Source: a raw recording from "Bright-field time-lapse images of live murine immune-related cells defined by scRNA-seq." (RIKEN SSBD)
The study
Single live mouse cells were filmed without labels, then isolated by an automated cell picker and profiled by single-cell RNA sequencing, which gave each cell its type. One set mixes three cell lines (T cell, leukemia, hematopoietic progenitor); the other uses primary blood mononuclear cells.

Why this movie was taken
It is one of many single-cell recordings in a collection pairing appearance over time with a sequencing-defined type. This cell was assigned to the leukemia line; that it was imaged in the three-line mixture is inferred from the file name. No treatment, stimulus or control is recorded; medium, temperature and substrate are unknown. Greyscale transmitted light, Nikon Ti2-E inverted microscope, 20x objective, one focal plane; brightness is optical contrast and depends on focus, not a reporter. Single panel, 30 frames, 1 min apart, 0 to 29 min. The field is a 32 x 32 µm crop, enlarged 4x (0.08 µm per pixel as shown), with fixed contrast. The crop appears to be re-centred on the cell in each frame (inferred), so travel cannot be read. Any other cell in view is of unknown type.

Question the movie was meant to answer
No specific question is recorded; what do the shape, outline and internal texture of this cell look like over 29 min, and do they change?

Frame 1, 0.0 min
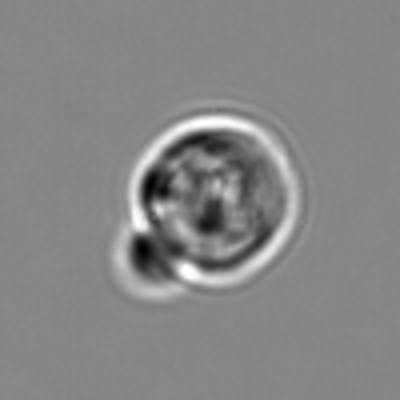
A single mouse leukemia-line cell, typed by its transcriptome after filming, sits rounded up with one protrusion on its flank. Blood-lineage cells in suspension hold this shape because a contractile actomyosin cortex under the plasma membrane balances internal pressure; where the cortex weakens or detaches, cytoplasm can push the membrane out as a bleb, which normally retracts once actin and myosin reassemble beneath it. The recording applies no known stimulus, so it asks how stable the outline and interior are over half an hour.

The cell body is about 13 µm across with a smooth, continuous edge, which suggests an intact membrane and an evenly tensed cortex over most of the surface. Its interior is coarsely textured, as expected from a large nucleus with chromatin and nucleoli crowded by organelles, although without labels I cannot assign the dark central patch to a nucleolus or draw the nuclear border.

The protrusion, roughly 5 µm wide, has a smooth rounded margin and joins the body over a broad base where the bright rim is interrupted. That favours a bleb or a uropod-like bulge, but an attached cell fragment or small neighbour is possible. Whether it retracts, persists or multiplies should help distinguish ordinary cortical activity from early apoptosis, which one frame cannot do.

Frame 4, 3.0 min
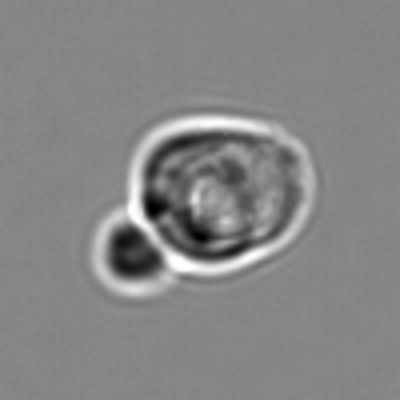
The cell is actively deforming: its cortex yields at a different place each minute while the rest stays rounded. A broad, thin-edged bulge forms on the flank just above the attached body at 1 min, a ruffled peak stands at the top at 2 min, and by 3 min the cell is drawn out to about 15 by 12.5 µm with its thinner-edged end pointing away from the attached body. Because that body stays on roughly the same side, whole-cell rotation alone does not explain the shift. One weak zone may be travelling around the cortex, as in the "circus" blebbing of other rounded cells, but at one frame per minute separate protrusions that form and retract fit equally well. The internal texture is rearranged too, probably as cytoplasm and nucleus shift.

The attached body has neither retracted nor multiplied. It now looks rounder, with the cell's rim continuous between them, so my first preference for a bleb is weakened; an adhering fragment or small cell, or a bulge on a narrow neck, is more likely.

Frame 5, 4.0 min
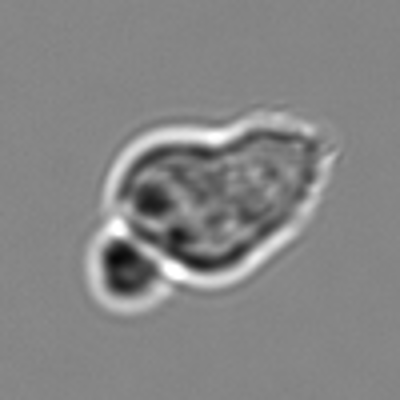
The cell is now polarising: it builds on the bulge present at 3 min instead of opening a new one elsewhere, stretching to about 18 to 19 µm long while its greatest width stays near 12.5 µm. Its outline therefore encloses about a fifth more area than at 3 min, so it is probably spreading or tilting flatter as it extends, rather than lengthening by narrowing. This persistence in one direction weakens my travelling weak zone ("circus" blebbing) idea, at least for this minute. The leading end has a ragged, thin edge with pointed corners, unlike a pressure-driven bleb's smooth dome, so actin polymerisation is probably pushing out a ruffling, lamellipodium-like front. Behind it, the smooth, rounded rear and a shallow waist on one side suggest that cortical contraction is helping to move cytoplasm forward. Whether the cell is crawling cannot be read from the re-centred crop.

Fine granular material fills the front, while a dark round structure about 2.5 µm across stands out near the rear; it could be a vacuole or another body rotated into focus. The attached body lies at the rear, where polarised leukocytes carry a uropod (PMC2808253), so a uropod-like bulge is again plausible. A continuous bright boundary still separates the two, however, so an adhering fragment or small cell remains possible.

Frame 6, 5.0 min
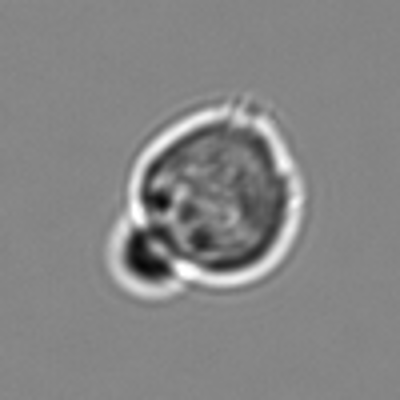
The cell has lost its polarised shape: the front is gone within a minute, and the body rounds from about 19 µm long to roughly 14 µm across. The shallow waist has also gone. Actin assembly at the front probably faded, or its grip failed, letting cortical tension pull the cytoplasm back. Recovering a smooth, continuous edge over most of the surface favours reversible cortical remodelling over progressive apoptotic fragmentation. A small tuft with fine spikes remains at the apex, perhaps a new ruffle or a retraction remnant, and a thinner-edged patch lies on the side facing away from the attached body.

The attached body persists, but the rim between them is now interrupted and dark material seems to bridge the gap. This revives a bulge on a neck, although a fragment overlapping the cell in this focal plane would look similar. The large dark structure at the rear is replaced by three smaller dark spots, more likely through rotation and refocusing than true division.

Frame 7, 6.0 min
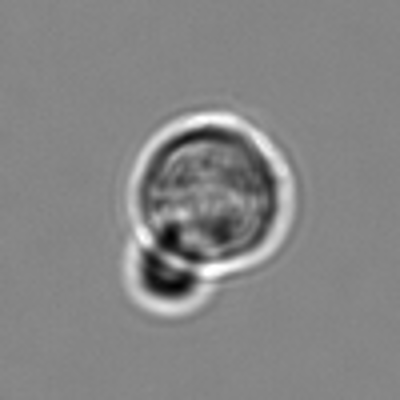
The cell has finished rounding up: the spiked tuft and the thin-edged patch are gone, and the body is a near-circle about 13 µm across, its width at the start. The protrusions were probably dismantled and their membrane drawn back under a cortex with more even tension; only a slight flattening remains on the flank opposite the attached body. This completes a cycle of extension and recovery, further support for reversible remodelling over progressive apoptosis.

The attached body and the nearest dark spots have all shifted around the cell in the same direction, the body by roughly 20° and the spots somewhat more. The cell and its attachment have therefore probably turned together, although internal flow may add to the spots' movement. A thin bright line now crosses most of the junction, again suggesting a boundary, so a separate fragment and a necked bulge both remain possible. A curved contour inside the rim could be the nuclear border, but defocus fringes can look similar.

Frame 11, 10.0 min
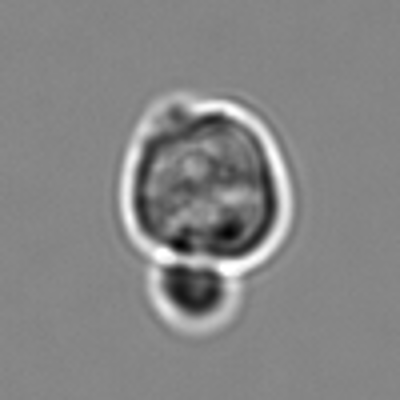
The cell's rounded state was only a pause: it runs a second cycle of extension and recovery, then starts another protrusion. It is tilted and oval at 7 min, and by 8 min draws out to about 16 µm, with a tapered, granular front ending in a ragged tip with fine projections. This again looks more like actin-driven ruffling than a smooth pressure bleb. The front collapses by 9 min, and at 10 min a small, thin-edged bump lifts near the apex.

Both major fronts, at 4 and 8 min, formed opposite the attached body, so the cell probably retains a front–rear bias through its rounded phases. That fits a uropod-like rear, but an adhering particle trailing behind would look similar. A bright boundary, blurred at 7 min, separates them again from 8 min on.

Two dark spots persist near the rear, so they are probably real organelles or inclusions, although their identity is unknown. Repeated recovery without fragmentation continues to argue against progressive apoptosis.

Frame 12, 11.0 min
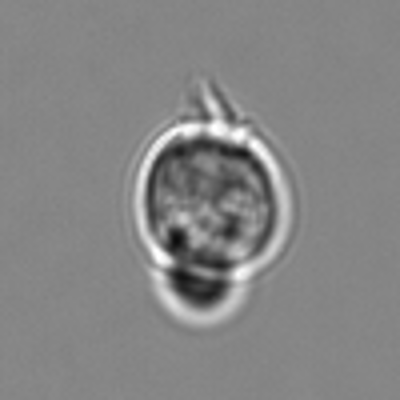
The cell aborts its newest protrusion instead of building a third broad front. The thin-edged bump at 10 min is gone, and a smooth, continuous rim has closed over that site. The body is now compact and nearly round, about 12 µm across compared with nearly 14 µm, probably because cortical tension drew it in, although a change in tilt or focus could also shrink the outline.

What remains at the apex is a narrow, tapering projection about 3.5 µm long, with bright knots in the rim at its base. It could be a ruffle seen edge-on, bundled actin spikes or a retraction fibre; it is too slender for a pressure-driven bleb. It again lies opposite the attached body, supporting a lasting front–rear bias.

The attached body projects less far and sits closer against the cell, with only a thin bright line between them. Partial drawing-in of a uropod-like bulge or greater overlap of an adhering fragment would both fit. The two dark spots persist near the rear, one fainter, probably through refocusing.

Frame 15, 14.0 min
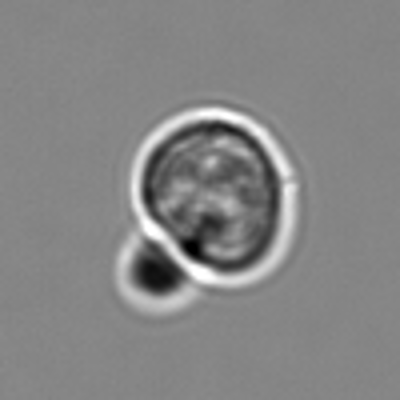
The cell completes a third cycle of polarisation and recovery, so my 11 min note was premature: the compact state was a pause, not the end of the front. By 12 min it tapers into a thin-edged apex. At 13 min it is pear-shaped and about 17 µm long with a small ragged tuft, as before roughly opposite the attached body. By 14 min it is back to about 13 by 14 µm with a smooth rim. Extension takes about two minutes and collapse one or less, as if weakly anchored actin growth is repeatedly overcome by cortical contraction. A tiny nick on one flank may be the tuft's remnant.

The attached body ends about 30° further around the cell. The dark spots cannot be followed through these minutes: one lies beside the junction at 12 min and another further round the rear at 13 min, so they do not show whether the interior turned with the body. With the body now rounder and the cell's bright rim continuous and flattened between them, an adhering fragment or small cell is favoured over a uropod-like bulge, though an unseen neck remains possible.

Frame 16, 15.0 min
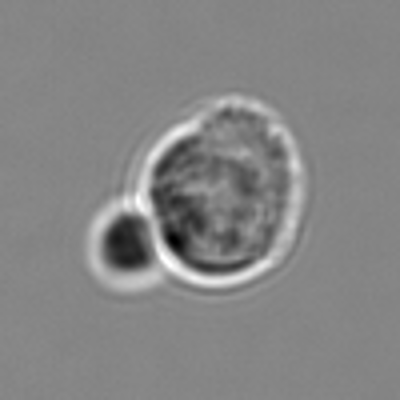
The cell starts a fourth extension, this time across a much wider stretch of cortex. About 40% of its margin, from the apex down the flank facing away from the attached body, has changed from a smooth, thick rim to a thin, finely uneven edge, while the rear and near side stay taut. Actin is probably assembling under this whole sector, with a ruffle folded into a bright knot near the apex. The low apical dome could instead be a bleb, but its uneven edge favours ruffling. Granular cytoplasm fills the sector, yet the cell has lengthened only to about 15 µm, so it is spreading its front more than elongating.

The attached body and the darkest rear spot both shift roughly 20° around the cell in the same direction, so cell and attachment have probably turned together. The body is rounder and projects farther, and the cell's rim now curves outward, unbroken, against it, which further favours an adhering fragment or small cell.

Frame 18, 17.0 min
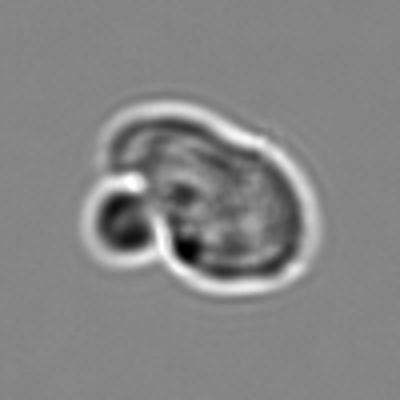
The cell turns its broad front into a narrow horn, then redirects its cytoplasm toward the attached body. By 16 min the wide ruffling sector has gathered into a tapered extension with an open, ragged tip, the cell is about 19 µm long, and its outer flank is pulled concave. Uneven cortical contraction probably squeezed the front to one side.

By 17 min the horn is gone, but the cell does not round up as in earlier cycles. It bends into a bean about 18 by 12 µm, with a smooth, thick-rimmed lobe beside the attached body. A new pressure-driven bulge or the horn swinging and widening would both fit. Either way, this weakens my lasting front–rear bias, since the newest lobe does not point away from that body.

The rim between them, continuous at 16 min, is now broken, with grey material spanning the gap. My 15 min preference for an adhering fragment is therefore weakened; a necked bulge is plausible again, although overlap could mimic one. The two dark spots persist nearby.

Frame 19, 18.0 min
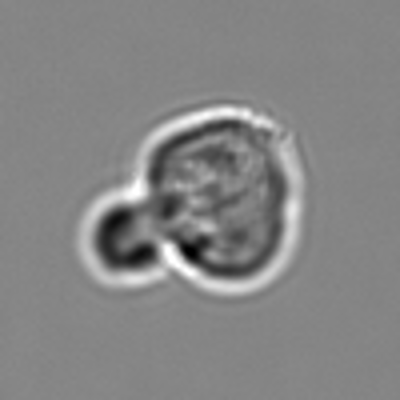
The cell withdraws the lobe it had pushed up beside the attached body and rounds up, shortening from a bean about 18 µm long to roughly 13 by 15 µm within a minute. The concave flank has filled out under a smooth, thick rim, so cortical tension has probably redistributed the cytoplasm, as in earlier recoveries. A short stretch of margin roughly opposite the attached body is now broken into fine knots and nicks, probably a small actin ruffle starting. The 17 min lobe was therefore a brief deviation, and a front–rear bias is plausible again.

The junction with the attached body has opened: the gap in the rim widens from about 2 to 4 µm, grey material runs through it, and the body's dark margin forms a C open toward the cell. This is the strongest evidence so far for a necked, uropod-like bulge sharing the cell's cytoplasm, although overlap remains possible. One dark spot now lies at the neck; the darkest stays at the rear cortex but looks elongated.

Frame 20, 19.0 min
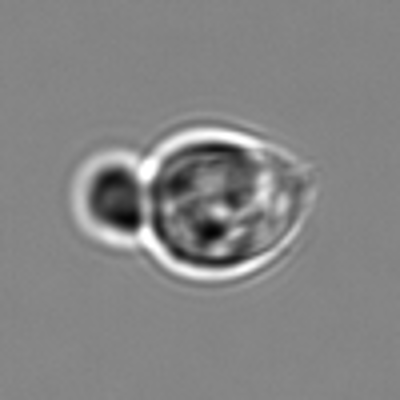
The cell starts another polarised extension, growing from the patch of fine knots seen at 18 min. The margin there has become a thin-walled cone about 4 to 5 µm long with a ragged, partly open tip, while the rear two-thirds stays round under a thick, smooth rim. Actin is probably pushing the tip out as cortical tension holds the rear; the cell is about 14 by 12 µm, so this is more a tapering than a lengthening. The front again points nearly opposite the attached body. Both have shifted the same way around the cell, which supports the front–rear bias and suggests that some whole-cell turning accompanied the change.

The junction has closed: a thin pale line and the cell's dark margin now cross the 4 µm gap. My 18 min case for an open cytoplasmic neck is therefore weaker; overlap of a separate body is plausible again, although a neck could constrict or tilt out of focus. The darkest spot, if the same one, has moved inward from the cortex, so internal flow or rotation in depth probably contributes.

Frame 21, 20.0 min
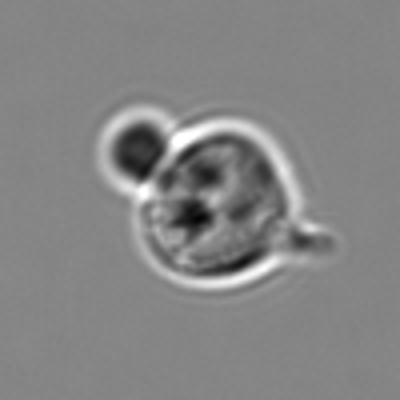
The cell concentrates its front into a narrow finger while the rest of its cortex rounds up. The thin-walled cone of 19 min is now a blunt projection about 4 µm long and 2 µm wide on a body about 13 µm across. Cortical tension has probably drawn most of the cone's cytoplasm back, leaving an actin-rich pseudopod, a folded ruffle or a retraction remnant. A pressure-driven bleb is less likely, because the projection is narrow and dark-cored rather than a smooth dome.

The projection, the attached body and the darkest spot all move roughly 30° around the cell in the same direction, so the cell has probably turned nearly as a unit. The front stays almost opposite the attached body, supporting the front–rear bias. The darkest spot now has a ragged outline, perhaps through clustering or refocusing.

The attached body looks rounder, with a pale line still crossing the junction. This modestly favours a separate fragment or small cell, although a constricted neck remains possible.

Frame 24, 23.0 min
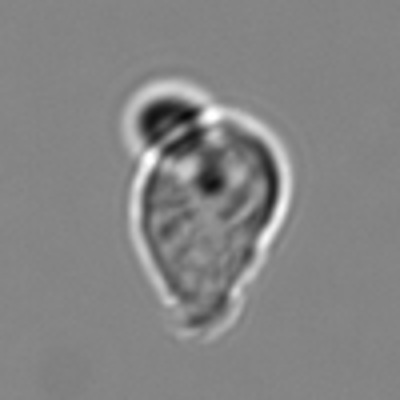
The cell replaces its narrow finger with a new broad front, so the rounding at 20 min was another pause. The finger has shrunk to a stub by 21 min, and by 22 min a folded fan about 5 µm wide spreads from the same region. By 23 min the cell is a pear about 18 by 12 µm, filled with granular cytoplasm behind a blunt, ragged tip. Renewed actin assembly probably built the fan, with contraction at the smooth, rounded rear then helping to push cytoplasm forward.

From 22 to 23 min the front shifts about 60° around the cell while the attached body moves only about 10°, so rotation alone cannot explain it. The fan probably slid along the cortex or was replaced by a neighbouring front; the uneven flank may be its remnant. The front still lies roughly opposite the attached body, supporting a loose front–rear bias.

The attached body changes from round to a dome on a broad base, with a pale line crossing the junction. Flattening of a soft adhering body, a uropod-like bulge drawing in, or overlap could each explain this.

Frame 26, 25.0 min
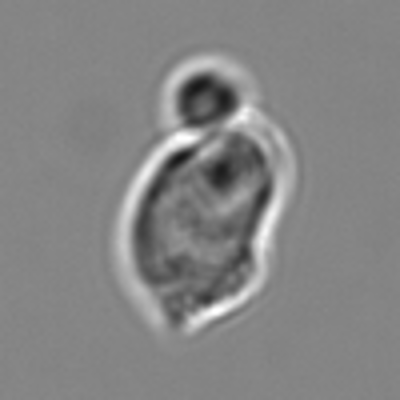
The cell keeps its front instead of collapsing, staying about 18 µm long from 23 to 25 min, so the rapid-collapse rhythm I described at 14 min does not hold for this extension. The front is remodelled meanwhile. At 24 min it splits into a central tongue and a straight, narrow flank prong, both blurred at their tips, probably ruffles or folds lifting out of focus. By 25 min these give way to a broad, granular wedge with a smooth oblique edge, and one flank is pinched behind it. New actin growth or merging of the lobes, with lateral cortical contraction, could produce this.

The attached body moves about 25° around the cell over these two minutes, while the front swings back and forth as its lobes are replaced and shows no clear matching turn. The two nevertheless stay roughly opposite throughout, so the front–rear bias survives a change of front without needing the whole cell to turn as a unit.

The attached body is round again on a narrower contact, weakening any permanent drawing-in at 23 min; grey material still spans a rim gap, so its identity stays open. Beside it, a doubled rim may mark a shallow bleb or a tilted edge.

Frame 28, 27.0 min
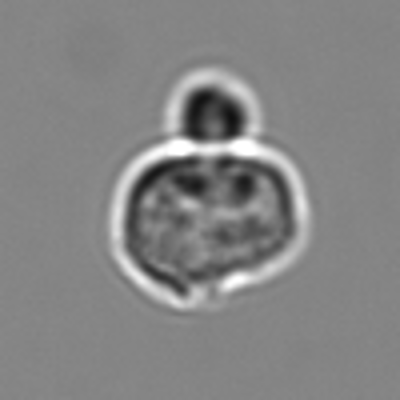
The cell takes down the front that had persisted since 23 min, over two minutes instead of in a single collapse. By 26 min the granular wedge has shrunk to a short, blunt lobe with a notch beside it and the flank pinch has filled out. By 27 min the lobe is gone and the cell is a squat oval, about 13 µm along its former front–rear axis and 16 µm across. Cortical contraction along that axis probably displaced cytoplasm sideways, although a change in tilt could contribute. A small gap with an overlapping edge remains opposite the attached body, probably a folded remnant of the front or a new ruffle, keeping the front–rear bias plausible.

The doubled rim at 25 min has resolved into one smooth edge, making a tilted edge or a retracted bleb equally possible. At the junction, a broken pale line at 26 min becomes a continuous, flattened bright band, modestly favouring an adhering fragment or small cell over an open neck. A second dark spot, faint at 26 min, is now clear, probably through refocusing.

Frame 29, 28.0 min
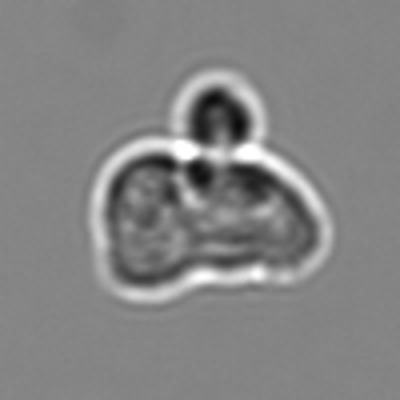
The cell now elongates across its former front-rear axis, going beyond the sideways spreading seen at 27 min: it stretches from about 16 to 19 µm in one minute and becomes two-lobed. Its outline gains about a sixth in area while its width barely changes, so it is probably also flattening or spreading, not only redistributing cytoplasm within the same footprint. The gap opposite the attached body has sealed, and the cortex there is drawn into a shallow concavity under a bright, continuous rim. Contraction along that stretch could push cytoplasm into both flanks, and active protrusion of the lobes probably contributes. One lobe is broad, smooth and granular; the other tapers to a thinner, slightly uneven edge, perhaps a new front. A one-sided indentation with no visible chromosome separation gives little support for division.

The attached body barely moves and now sits midway between the lobes, so the front-rear bias is weakened again, as at 17 min. The darkest spot now lies against the junction beside a pale oblique line, which could be an internal fold or a nuclear edge. The junction's pale band is thinner and crossed by a grey streak, leaving the body's identity open.

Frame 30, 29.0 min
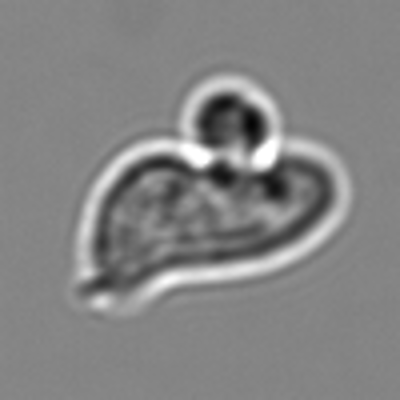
The cell re-polarises into its longest shape so far, growing from about 19 to 23 µm in one minute, and also reaches its largest footprint: its outline encloses about two-thirds more area than at the start. Stronger contact with the substrate or flattening could explain that spread, although a tilt can contribute. The lobe that was broad and smooth at 28 min now narrows to a thin-edged tip with a dark spike and bright knot, so actin is probably driving a new ruffling front there. The opposite lobe has become smooth and thick-rimmed, like earlier rears, so my guess that it was the new front was wrong. The shallow concavity now lies just behind the tip, where lateral contraction may be helping to taper the cell.

The attached body sits on the flank, roughly 135° from the tip, leaving the front–rear bias loose at best. It is rounder and set in a notch, but grey material still interrupts the junction, so its identity stays unresolved. The second dark spot has sharpened, probably through refocusing.

The recording ends mid-extension, after repeated remodelling without visible fragmentation of the main body. This favours an active, motile-like cortex over progressive apoptosis, but does not demonstrate migration.

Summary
The cell alternates between a rounded state, set by cortical tension, and a polarised state with a thin, ragged front. Without labels, the mechanism is inferred: actin assembly probably pushes the front out, and actomyosin contraction reshapes the body and helps withdraw it.

It starts about 13 µm across with a smaller body attached, stretches to about 18 to 19 µm at 4 min and is round again by 6 min. Further fronts at 8 and 13 min each collapse within about a minute. A broad front at 15 min narrows to a horn at 16 min, and the cell bends into a bean at 17 min before rounding. A finger at 20 min gives way to a new front that holds the cell near 18 µm from 23 to 25 min and is withdrawn by 27 min. The cell then elongates sideways and ends about 23 µm long at 29 min. Most fronts lie roughly opposite the attached body; the bulge at 1 min and the lobes at 17 and 28 min are exceptions, and the tips at 16 and 29 min are oblique. Between 13 and 25 min the front and the attached body both travel roughly half a turn around the cell, so the whole axis reorients.

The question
The movie answers the descriptive question clearly for outline and partly for texture. Shape changes repeatedly and reversibly, from near-round (0, 6, 11 min) to pear, bean and long tapered forms (13, 17, 23, 29 min). The edge switches between a smooth, thick rim and a thin, ragged front (4, 15, 23 min). The outlined area also grows, from about 120 to 135 µm² in the early rounded states to about 140 to 165 µm² at 20 to 27 min and about 210 µm² at 29 min, probably by flattening or spreading. The interior stays coarsely granular and rearranges; one or two dark spots are often visible, but rotation and focus confound tracking. Repeated recovery without visible fragmentation favours active cortical remodelling over progressive apoptosis.

Three other leukemia-line recordings from the collection show ragged fronts and repeated reshaping too, whereas one T-line and one progenitor-line cell stay near-round with small surface bumps. The behaviour is therefore not peculiar to this cell, although so few cells cannot establish a difference between lines. The movie cannot show migration, molecular cause or the attached body's identity.

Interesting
1. Fronts tend to form opposite the attached body. It could be a uropod, the rear structure of polarised leukocytes (PMC2808253) that some human chronic lymphocytic leukemia cells form spontaneously (PMC7010256), or an adhering fragment or small cell that biases polarity or is simply carried to the rear. The open junction at 18 min, and another leukemia-line cell with a similar rear knob on a visible neck, lean toward a uropod; the unbroken rim at 14 and 27 min, and free round particles in another recording, keep the alternative open. I am moderately sure of the bias and unsure of the cause. Membrane dye, a cytoplasmic photobleaching test across the junction and z-stacks would test continuity; detaching the body, if separate, would test its influence.

2. The cell may be becoming more spread and its extensions longer-lived: early fronts collapse within about a minute, the 23 min front persists, and the outlined area is largest at the end. This could reflect stronger adhesion or more stable polarity, but a tilt or focus change could contribute and confidence is low with one cell. Longer, faster movies with an F-actin reporter, z-stacks, varied adhesion and myosin inhibition would test it.

3. Dark spots often lie near the attached body, including at 6, 17, 23 and 29 min. They could be vacuoles, lysosomes or lipid droplets held at the rear; the similar knob in another leukemia-line cell also holds a dark spot. In migrating T cells mitochondria gather at the uropod (PMC3428288), so sorting of organelles to the rear has precedent. I am moderately sure of the location, not of the spots' identity or continuity. Organelle dyes and three-dimensional tracking would test this.

